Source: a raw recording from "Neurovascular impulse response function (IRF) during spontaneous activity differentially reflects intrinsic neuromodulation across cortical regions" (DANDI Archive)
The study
The authors image the dorsal cortex of awake, head-fixed mice during spontaneous activity, and ask whether the coupling between neuronal activity and haemodynamics depends on neuromodulation. Pupil, whisking and body movement track arousal.

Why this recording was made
It is one of many resting-state runs, not chosen for what it shows, so it may be uneventful. A female Thy1-jRGECO1a mouse with GRAB-NE is seen through windows over both hemispheres, anterior up (possibly rotated or mirrored). Left: neuronal calcium (jRGECO1a). Middle: norepinephrine (GRAB-NE). Right: total haemoglobin (blood volume, from reflectance; dilating vessels brighten). All show the same field; brighter is more. Each pixel's clip median is subtracted, so constant differences are lost. Ranges: calcium -4.9 to +9.1% dF/F, GRAB ±3.0% dF/F, haemoglobin -2.0 to +2.6 µM. The clip lasts 54 s (181 frames, 0.3 s apart); the middle and right panels are sampled every 0.6 s with one frame interpolated between. No stimulus; scale not recorded. Single cells are not resolved. Fluorescence is corrected for haemoglobin absorption, but vessel artefacts can remain; motion and bleaching were not further corrected.

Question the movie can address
How do calcium, norepinephrine and blood volume vary over space and time at rest, and how do they relate to each other and to the behavioural measures?

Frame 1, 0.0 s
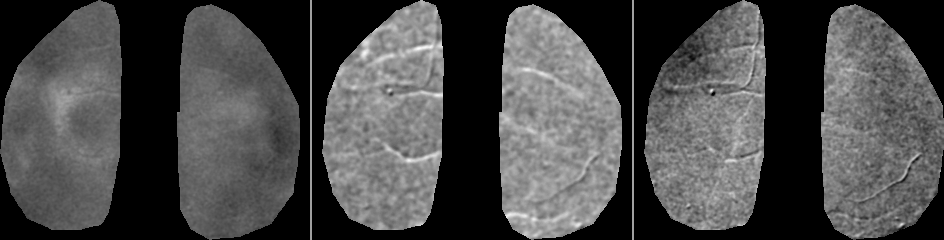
The dorsal cortex of an awake mouse is running without a stimulus, its two hemispheres joined by callosal connections that tend to keep matching areas active together. Thy1-driven jRGECO1a reports calcium in excitatory neurons, pooling the spiking and dendritic activity of many cells. GRAB-NE reports norepinephrine, released across cortex by locus coeruleus axons whose firing rises with arousal. In other work, active neurons and their neighbours dilate arterioles, so blood volume rises about a second or so later, whereas norepinephrine can constrict vessels. The recording probes how these influences combine; pupil, whisking and movement are not displayed, so arousal cannot be read directly.

At this moment neuronal activity is modest, mostly near each site's median. A curved patch in the central part of one hemisphere, probably sensorimotor cortex, is mildly raised, with a fainter, more diffuse counterpart opposite. Norepinephrine appears slightly above its median and nearly uniform, as expected of a diffusely projecting system. Blood volume is close to median overall, slightly raised around the stronger calcium patch (0.2–0.4 µM) and lowest in the anterolateral cortex of that hemisphere (about -0.8 µM). Because vessels lag neurons, the slight central rise would reflect activity before the clip rather than this patch. Sharp vessel outlines shared by the GRAB-NE and haemoglobin maps could be slight brain motion or residual absorption, so they are not evidence of norepinephrine release or dilation.

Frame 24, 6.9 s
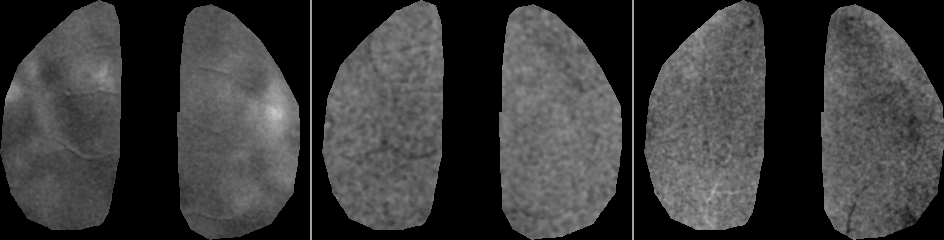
Excitatory activity is switching rapidly among paired cortical areas. By 1.2 s, calcium is high in lateral, probably somatosensory, and anteromedial areas of both hemispheres while the cortex between them is low. By 2.4 s it is low across much of both hemispheres. Small paired anterolateral foci at 3.6 s are followed by a stronger bilateral rise there at 5.7 s, while lateral cortex is low. By 6.9 s a lateral patch is active again, stronger in one hemisphere. This near-symmetry fits callosal or shared thalamic drive, though coupling is not strict.

Norepinephrine moves more uniformly, from slightly above median to below by 3.6 s, then stays near or just under it, perhaps reflecting falling arousal. Blood volume peaks briefly at 3.6 s, mainly in one hemisphere, without matching the earlier calcium patches. That could be delayed or global dilation, but the simultaneous GRAB-NE dip also allows residual absorption or motion. Slightly higher anterolateral blood volume at 6.9 s may follow the 5.7 s activity.

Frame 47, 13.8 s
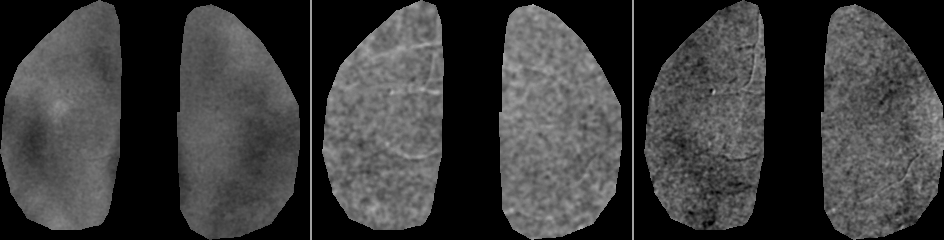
Anterolateral cortex in both hemispheres fires repeatedly and its vessels fill with blood, the clearest match so far between activity and haemodynamics. Paired anterolateral foci light up at 7.2 s and again at 7.8–8.1 s, while lateral and more posterior areas fall well below median. Blood volume climbs over the same anterior territory from 7.8 s and peaks there near 9.0 s (1.6–1.9 µM), as expected if arterioles dilate about a second after these bursts.

Activity then moves on: paired lateral, probably somatosensory, patches fire at 8.4 s, medial-central and posterior cortex of both hemispheres at 9.0–9.6 s. After a widespread lull, one hemisphere alone produces a very strong lateral burst at 13.2 s, and within 0.3 s both medial-central areas are active instead.

Blood volume swings across the cortex, high at 10.2 s, low at 10.8–11.4 s, high at 12.6 s and low again at 13.8 s. The 10.2 s peak may partly follow the 9.6 s activity, but the larger 12.6 s swing has no matching calcium burst. GRAB-NE tends to move oppositely. Norepinephrine-driven constriction is possible, but so is residual haemoglobin absorption, especially as anterior GRAB-NE dips where blood volume rises. Vessel edges that reverse contrast between 9.6 and 10.2 s indicate slight brain motion, perhaps from body movement, rather than vessel dilation.

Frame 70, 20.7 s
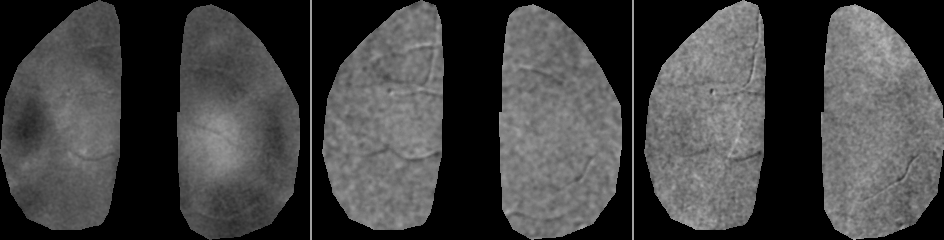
Blood volume now follows local excitatory activity at a plausible delay. Paired anterolateral foci rise in calcium at 15.0–15.3 s, and by 16.2 s those territories fill with blood while activity has moved to lateral, probably somatosensory, cortex on both sides. At 17.4 s a medial-central area, probably limb or trunk sensorimotor cortex, becomes strongly active in one hemisphere and more weakly in the other; blood volume is relatively higher there at 18.0–18.3 s, after calcium has fallen. A lag of about a second fits arteriolar dilation driven by local activity.

Activity between the hemispheres is coordinated but not locked. At 19.5 s a lateral burst is much stronger on the side that led at 17.4 s. Both medial-central areas then fire at 20.4 s (about 4%), somewhat more strongly in the other hemisphere, which still holds the brighter patch at 20.7 s.

GRAB-NE oscillates rather than shifting: above median at 15.0 s, low at 15.6–16.2 s, above again at 16.8 s and low at 17.4 s. Reversals of about 1% within 0.6 s are hard to reconcile with a sensor that decays over seconds in brain slices (PMC10272411), so they are poor evidence of changing arousal. The deepest dip overlies the blood-filled anterolateral cortex, so residual haemoglobin absorption remains likely.

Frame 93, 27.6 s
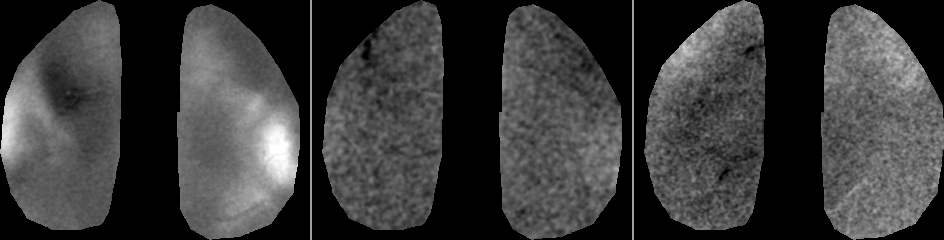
Excitatory activity keeps alternating between lateral, probably somatosensory, anterolateral and medial-central sensorimotor cortex, with either hemisphere able to dominate. The hemisphere favoured at 20.7 s produces a strong lateral burst at 21.6–21.9 s. At 22.8 s both medial-central areas fire (4–5.5%); by 23.1 s the opposite hemisphere is the brighter, along a crescent at its lateral and anterior border. Small paired anterolateral foci fire at 24.9 s and again at 26.7 s. After a quieter, laterally depressed state at 25.2 s, lateral cortex fires bilaterally at 27.6 s, again unequally. Shared thalamic or callosal input, weighted differently on each side, could explain this.

Blood volume follows these bursts locally, with a strength that varies. It is only briefly higher than the rest of the hemisphere over the lateral focus at 22.8 s, modestly raised medial-centrally at 23.4–24.0 s, and clearly raised over both anterolateral territories at 25.2–25.8 s (to about 1 µM), about a second after the 24.9 s foci. A burst lasting one or two samples may drive too little dilation to stand out from the cortex-wide swings.

GRAB-NE falls by about 1.5% between 22.8 and 23.4 s, rises at 25.2 s as blood drops, falls at 25.8 s and again by 27.6 s. Norepinephrine-driven constriction is possible, but such rapid swings also suggest residual absorption or motion. At 27.6 s, however, both are low centrally in one hemisphere, so simple inversion cannot explain everything.

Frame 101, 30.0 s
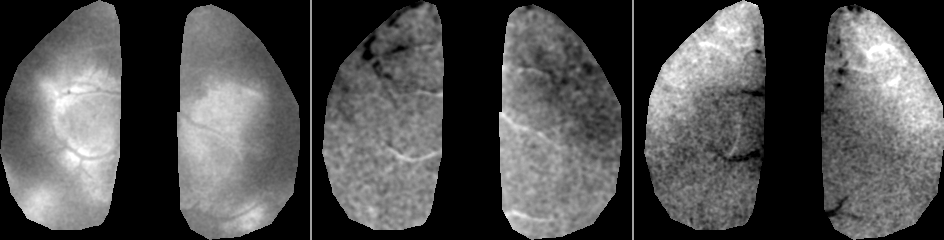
Excitatory activity moves forward through lateral cortex, then gives way abruptly to medial cortex. The lateral, probably somatosensory, activity of 27.6 s shifts anteriorly on both sides through 28.8 s, and at 29.1 s fills an oblique anterolateral band, stronger in one hemisphere. It fades by 29.7 s, when small paired medial foci appear. Within 0.3 s, medial-central and posterior areas are active in both hemispheres while lateral cortex is low. Such fast, bilateral recruitment suggests shared thalamic or callosal drive.

Blood fills lateral cortex from about 28.5 s and anterior and anterolateral cortex strongly by 29.7–30.0 s, consistent with arteriolar dilation about a second after activity there. The newly active medial cortex still has low blood volume, as expected if dilation lags.

GRAB-NE dips broadly around 29.1 s, then becomes the spatial opposite of blood volume: low anteriorly, higher posteriorly. Norepinephrine could be constricting posterior vessels, but the matching boundary and opposite-contrast vessels make residual haemoglobin absorption, with some motion, more likely.

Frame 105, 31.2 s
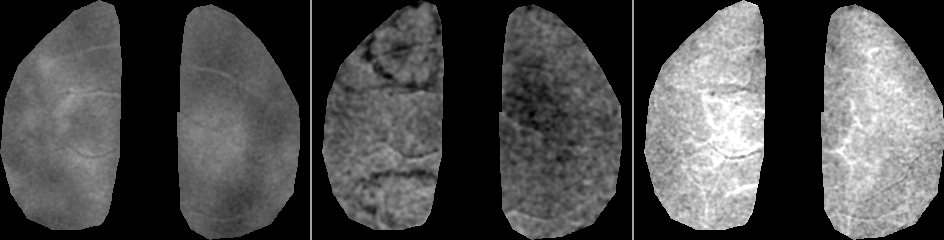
The medial-central burst fades within about a second and its vessels dilate in its wake, the clearest local coupling so far. Excitatory calcium peaks in both hemispheres at 30.3 s (7–8%), halves by 30.6 s, lingers at 2–4% at 30.9 s and is close to median by 31.2 s.

Blood volume first rises across the whole cortex, by about 1.5 µM at 30.6 s and still highest anteriorly, so a cortex-wide dilation, perhaps linked to movement and arousal, is added to the local response; whisking and body movement are both above their recording medians at 30–32 s. By 31.2 s the anterior excess subsides and blood fills a branching medial network, probably pial arterioles, and the tissue between its branches, about a second after the calcium peak. Such branch-by-branch brightening favours real dilation, although the paired bright and dark edges along one large vessel suggest some motion.

The hemisphere with the slightly higher peak (8% against 7%) fills less than its partner (1.5 against 2.1 µM). The partner's area was active as long or longer, and its calcium summed over the burst is at least as large, so filling may follow total activity better than the peak.

GRAB-NE falls, most deeply in the hemisphere with the weaker local blood rise. Simple residual absorption therefore does not explain the whole pattern; falling norepinephrine may contribute, but its patchiness leaves this uncertain.

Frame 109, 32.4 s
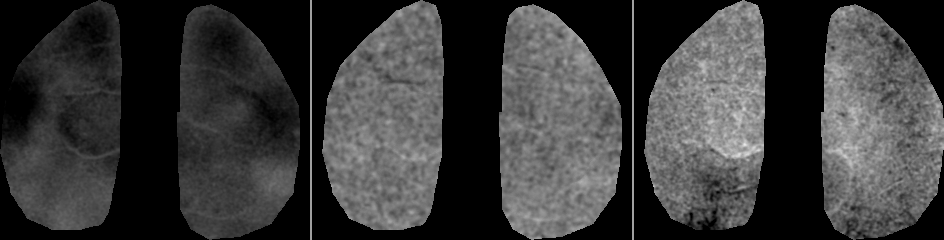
Excitatory cortex leaves a brief lateral burst for broad quiet, while blood drains from around the medial vessels that filled after the 30.3 s activity. At 32.1 s calcium is raised in lateral and anterolateral patches, stronger in one hemisphere. By 32.4 s anterior and much of lateral cortex are well below median on both sides, and posterior areas are relatively spared. Such abrupt bilateral quieting probably reflects loss of a shared synaptic drive.

Blood volume contracts toward the medial branches by 31.8 s, then fades there too, outlasting the calcium burst by over a second, as expected if arterioles relax slowly. It falls deepest in the posterior cortex of one hemisphere, despite relatively preserved calcium there.

GRAB-NE recovers broadly to slightly above median by 31.8 s, then eases and is nearly uniform. Renewed norepinephrine could aid constriction, but residual absorption could also raise GRAB-NE as blood falls. At 32.4 s, however, the posterior blood trough has no GRAB-NE counterpart, so neither simple inversion nor local norepinephrine release explains it.

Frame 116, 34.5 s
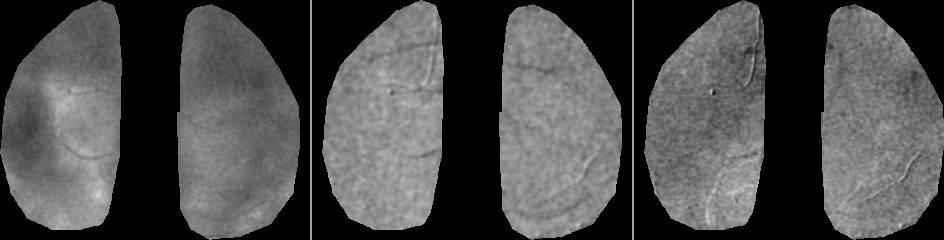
Excitatory activity rebounds from the quiet state, then shifts from lateral to posterior cortex and on toward medial-central areas. At 32.7 s lateral, probably somatosensory, cortex and anterior foci fire on both sides. By 33.0 s lateral cortex is low and more central areas are modestly raised. Calcium falls widely by 33.6 s, then posterior cortex, probably including visual areas, activates bilaterally at 33.9 s (4–5%). It weakens faster in one hemisphere, while the other still holds about 3% at 34.5 s, when that hemisphere's medial-central area is becoming active. Shared thalamic or callosal input could synchronize the posterior onset, while its duration differs between sides.

Posterior blood volume recovers from its 32.4 s trough and rises in both hemispheres by 34.2 s (to 0.4–0.5 µM), standing out more from the rest of the cortex, and along visible branches, on the side whose activity lasts longer. It had begun to recover by 33.6 s, before the posterior burst, so only the later part can be that burst's dilation. One medial vessel and the central tissue around it are briefly low in the same hemisphere at 33.6 s.

GRAB-NE rises at 33.0 s, falls at 33.6 s and rises again at 34.2 s. The first two moves oppose blood volume, but at 34.2 s both are up, so constriction or residual absorption could explain only part of this; shifting vessel edges, some with matching contrast in both maps, point to motion as well.

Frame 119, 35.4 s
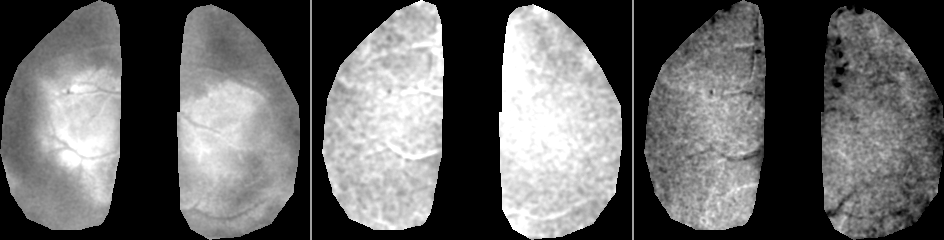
Neuromodulatory state probably shifts here: the norepinephrine signal rises across both hemispheres just as medial-central, probably limb or trunk sensorimotor, cortex activates. Excitatory calcium, already raised in one hemisphere at 34.5 s, climbs there and recruits its partner from 34.8 s. By 35.4 s both areas are strongly active (about 7%) while anterior and lateral cortex rise much less.

GRAB-NE is near median at 34.8 s and about 2% above it by 35.4 s, the largest rise yet. It extends well beyond the calcium patches and is strongest medially in the hemisphere with slightly weaker calcium, as expected of a diffuse locus coeruleus burst rather than local crosstalk. Sharp paired vessel edges at 34.8 s indicate brain motion, and whisking and body movement over these seconds are above their recording medians. In another mouse a control sensor that cannot respond to norepinephrine also rose about 2% as movement rose, so release is likely but not proven.

Blood volume falls laterally and posteriorly in the hemisphere with the larger GRAB-NE rise, but climbs by about 0.7 µM medial-centrally in the other, which had been active since 34.5 s. Residual absorption therefore cannot explain the whole GRAB-NE rise. Constriction is possible in the first hemisphere; in the second, local dilation has already begun.

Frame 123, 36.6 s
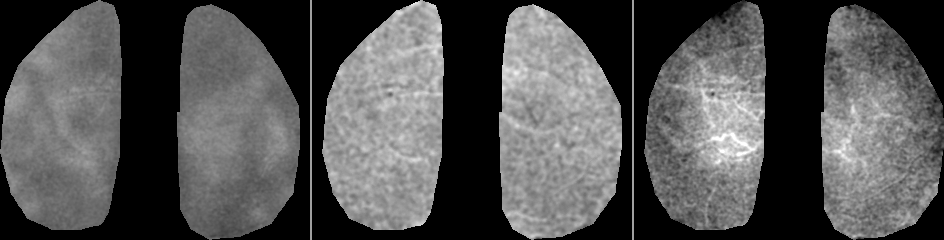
The medial-central burst, about two seconds long, peaks and ends, and its arterioles dilate. Excitatory calcium peaks bilaterally at 35.7 s (7.5–8%). By 36.0 s one hemisphere's patch has dimmed in its core while a crescent at its lateral and posterior border stays active, so subareas probably switch off at different times, perhaps through local inhibition. Both patches fall to about 2% by 36.6 s.

Blood is already high in this territory by 36.0 s, and by 36.6 s it fills a branching pial network and the tissue around it, about a second after the calcium peak. The hemisphere that became active first, and stayed active longer, fills more (1.4 against 1.0 µM), although its peak is no higher. Blood volume over the rest of the cortex is near or below median, so the dilation is local. Shared vessel edges at 36.0 s indicate motion, but the later branches brighten without paired dark edges.

GRAB-NE falls from its 35.4 s peak but stays 0.8–0.9% above median at 36.0 and 36.6 s across both hemispheres, as high as almost any earlier value. The rise has therefore become a sustained elevation, which favours a shift in arousal, and the pupil widens from 22 to 25% of eye diameter. Without a matching GRAB-NE trough, the medial filling argues against simple inversion here, and raised norepinephrine, if real, has not prevented local dilation.

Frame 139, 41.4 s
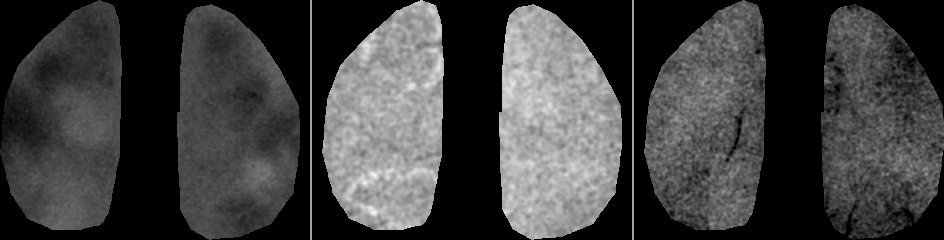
The norepinephrine signal remains raised across both hemispheres, prolonging the elevation that began at 35.4 s. GRAB-NE climbs again to 1.5–1.7% at 37.2–37.8 s and is still 0.6–1.0% above median at 40.2–41.4 s. The pupil is wider than at any earlier point in the clip (23–25% of eye diameter), so an arousal shift is likely. Brain motion at 37.8 and 39.6 s accompanies it, and in another mouse a control sensor blind to norepinephrine rose 1.5–1.9% during pupil dilation and movement, so the whole elevation need not be release.

Medial-central neurons fire again on both sides at 36.9 s (about 4%), 37.8 s and 39.3–39.6 s (2–3%). The branching vessels lose their high filling by 37.2–37.8 s, yet medial-central blood volume stays above the surrounding cortex on both sides through 38.4 s, so local dilation continues while GRAB-NE is raised. Blood volume then falls widely at 39.0–39.6 s (about -1 µM), recovers to near median at 40.2 s and is low again by 41.4 s. Norepinephrine-driven constriction could produce this cortex-wide fall. But GRAB-NE halves just as blood recovers and rises as it falls again, so residual absorption may contribute. One medial vessel darkens without a paired bright edge, suggesting real blood loss, though its type is unclear.

Lateral and posterolateral patches also remain active until 41.1 s; by 41.4 s excitatory activity is mostly low, with weak, unequal foci remaining.

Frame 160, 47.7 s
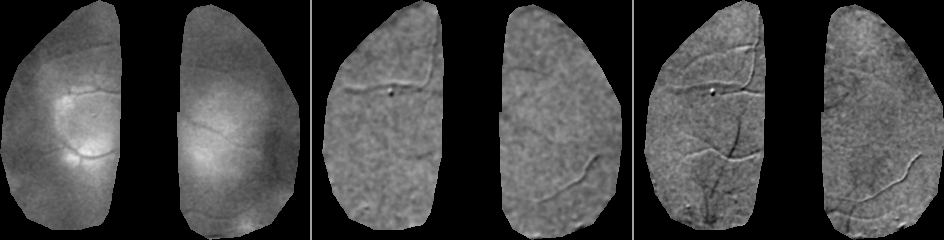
Excitatory activity escapes the quiet state and alternates between medial-central and lateral cortex, ending in a strong medial-central burst. Medial-central cortex is moderately active in both hemispheres at 42.6 s (about 2%). By 43.5 s the core of one has faded, leaving a crescent at its lateral border, while lateral, probably somatosensory, patches fire on both sides. Medial-central areas return weakly at 44.7–45.0 s. At 46.2 s a bilateral band of anterolateral to lateral cortex fires while the medial-central areas fall below median, and all is low by 46.8 s. At 47.4–47.7 s both medial-central areas fire strongly (about 4%). The crescent resembles that at 36.0 s, suggesting a subarea with its own timing.

The norepinephrine elevation ends unevenly: GRAB-NE is still mildly raised at 42.0–43.2 s, below median at 43.8 s, briefly up at 44.4 s and then fluctuates around median. The pupil remains as wide as before (21–22% of eye diameter), so arousal may outlast the sensor signal.

Blood volume recovers by 42.6 s and rises broadly at 45.6 s. No clear local filling follows the 43.5 s lateral burst in one hemisphere or the 46.2 s anterolateral band; the other hemisphere's 43.5 s patch is only slightly above its surroundings. Blood and GRAB-NE are both low in one hemisphere at 46.8 s, against simple inversion. Paired vessel edges show continuing motion; dilation to the newest burst may be pending.

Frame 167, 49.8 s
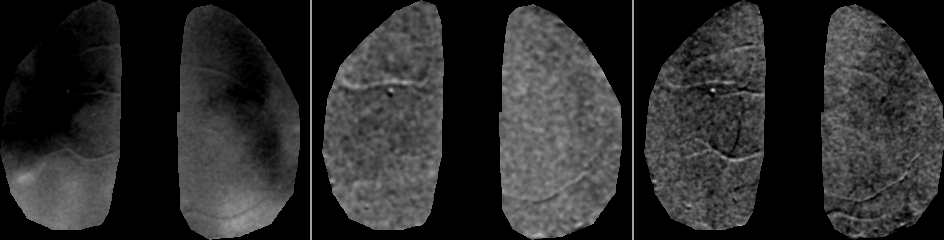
Excitatory cortex passes its burst from medial to lateral areas and then falls into the deepest quiet of this stretch. The medial-central activity is fading by 48.0 s. Lateral, probably somatosensory, cortex activates on both sides at 48.3 s and peaks at 48.6 s in one hemisphere, where it is much stronger. From 49.2 s calcium drops anterolaterally, and by 49.8 s it is far below median across anterior and lateral cortex of that hemisphere, reaching into its medial-central area (about -3%), and along a narrower lateral band and the anterior cortex opposite, where the medial-central area is relatively spared. Posterior cortex stays near or slightly above median, so this is regional, probably a loss of shared synaptic drive with local inhibition contributing.

The dilation pending after 47.7 s is slight: medial-central blood volume stands only about 0.2 µM above the rest of each hemisphere at 48.6 s, as might be expected after a burst of two samples, and by 49.8 s blood volume is low widely (about -0.8 µM). GRAB-NE dips at 48.0 s and rises across both hemispheres at 49.2 s, perhaps favouring constriction, but the rise is brief. By 49.8 s GRAB-NE and blood are both low centrally in one hemisphere, against simple inversion.

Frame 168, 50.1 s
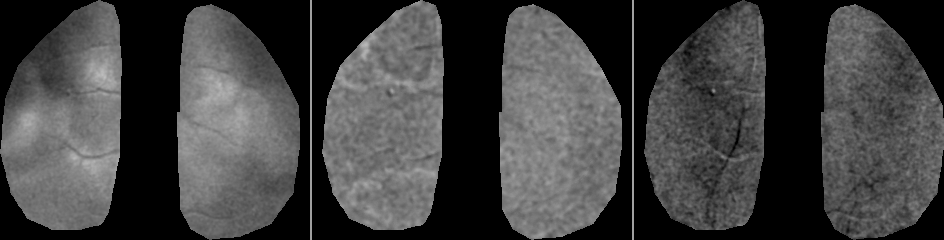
Excitatory cortex rebounds from its deep quiet within 0.3 s. In the hemisphere that was most depressed, calcium climbs from far below median to well above it in two separate foci, one anteromedial and one lateral, probably somatosensory. The other hemisphere activates mainly an anteromedial-to-central patch matching the first focus, with only a weak lateral counterpart. Anterolateral cortex stays low in the more depressed hemisphere and only reaches median in the other. So fast a return in separated, partly paired areas suggests that shared thalamic or callosal drive has resumed, perhaps helped by rebound excitability after the silence.

Blood volume is still low, and lowest anterolaterally (about -1 µM in the more depressed hemisphere), consistent with vessels following the 49.2–49.8 s neuronal trough at a delay; elsewhere it is beginning to recover. A medial branching vessel is dark without a paired bright edge, suggesting real blood loss. Dilation to this rebound would not yet be expected.

GRAB-NE edges up toward median without focal release, but this value, like the blood volume, is interpolated. Vessel outlines that reverse contrast in calcium indicate motion.

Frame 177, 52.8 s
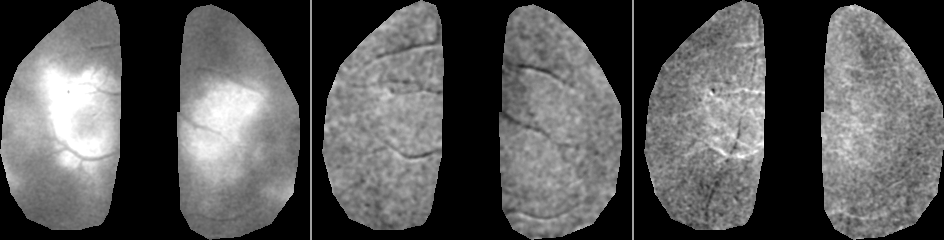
Excitatory cortex loses its rebound within 0.3 s, then produces one of the strongest medial-central bursts of this recording. At 50.4 s calcium is low widely, deepest laterally in the hemisphere opposite the 49.8 s trough, so shared drive had not stably resumed as I suggested. After brief lateral activity at 51.0 s and quiet at 51.6 s, both medial-central areas ignite by 51.9 s, probably through shared thalamic or callosal input. One hemisphere starts brightest at its borders; by 52.8 s activity has intensified and spread anterolaterally around a less active core, again suggesting subareas with their own timing.

Blood volume, low there at 51.6 s, rises over both active territories by 52.8 s, about a second after onset, consistent with local arteriolar dilation. One medial vessel stays dark, so filling is not uniform.

GRAB-NE rises briefly at 50.4 s and again at 52.2 s, then eases as blood rises. Brief norepinephrine release or residual absorption could contribute, while vessel edges reversing contrast indicate motion, perhaps movement accompanying the burst.

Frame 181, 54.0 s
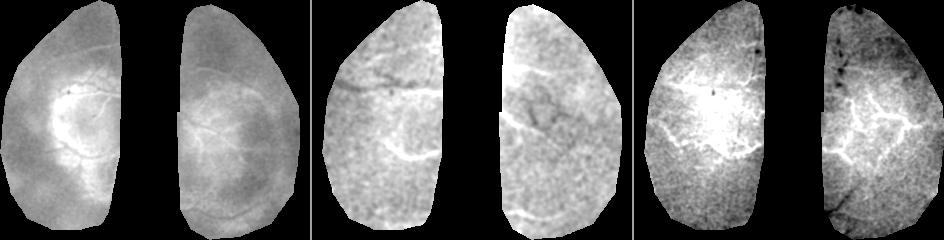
The strong medial-central burst passes its peak but has not ended, and its arterioles dilate, one of the clearest examples of local neurovascular coupling here. Excitatory calcium peaks in both hemispheres at 53.1 s (about 8.5%) and declines only slowly: at 54.0 s it is still about 7% on one side and 6% on the other. The less active side no longer stands out sharply because calcium is raised across the wider hemisphere, while the more active side keeps a crescent along its lateral and posterior border, again suggesting a slower subarea. Fine vessels appear bright in the calcium map, so the haemoglobin correction is imperfect and these late values may be somewhat inflated. The burst coincides with the strongest body movement of the clip and vigorous whisking, as expected of limb and trunk cortex.

Branching vessels, probably pial arterioles, fill conspicuously by 53.1 s, and blood volume is still climbing at 54.0 s, to about 2 µM. The more active hemisphere also fills the tissue between branches more strongly. Anterior blood volume is near or below median opposite, so the increase is regional.

GRAB-NE, near median at 53.4 s, rises widely by about 1.5% at 54.0 s, probably with arousal or movement, but only one real sample shows this. Its rise over blood-filled cortex argues against simple inversion, although fine branches bright in blood volume are dark in GRAB-NE, pointing to residual absorption. If norepinephrine did rise, any constriction has not yet overridden local dilation.

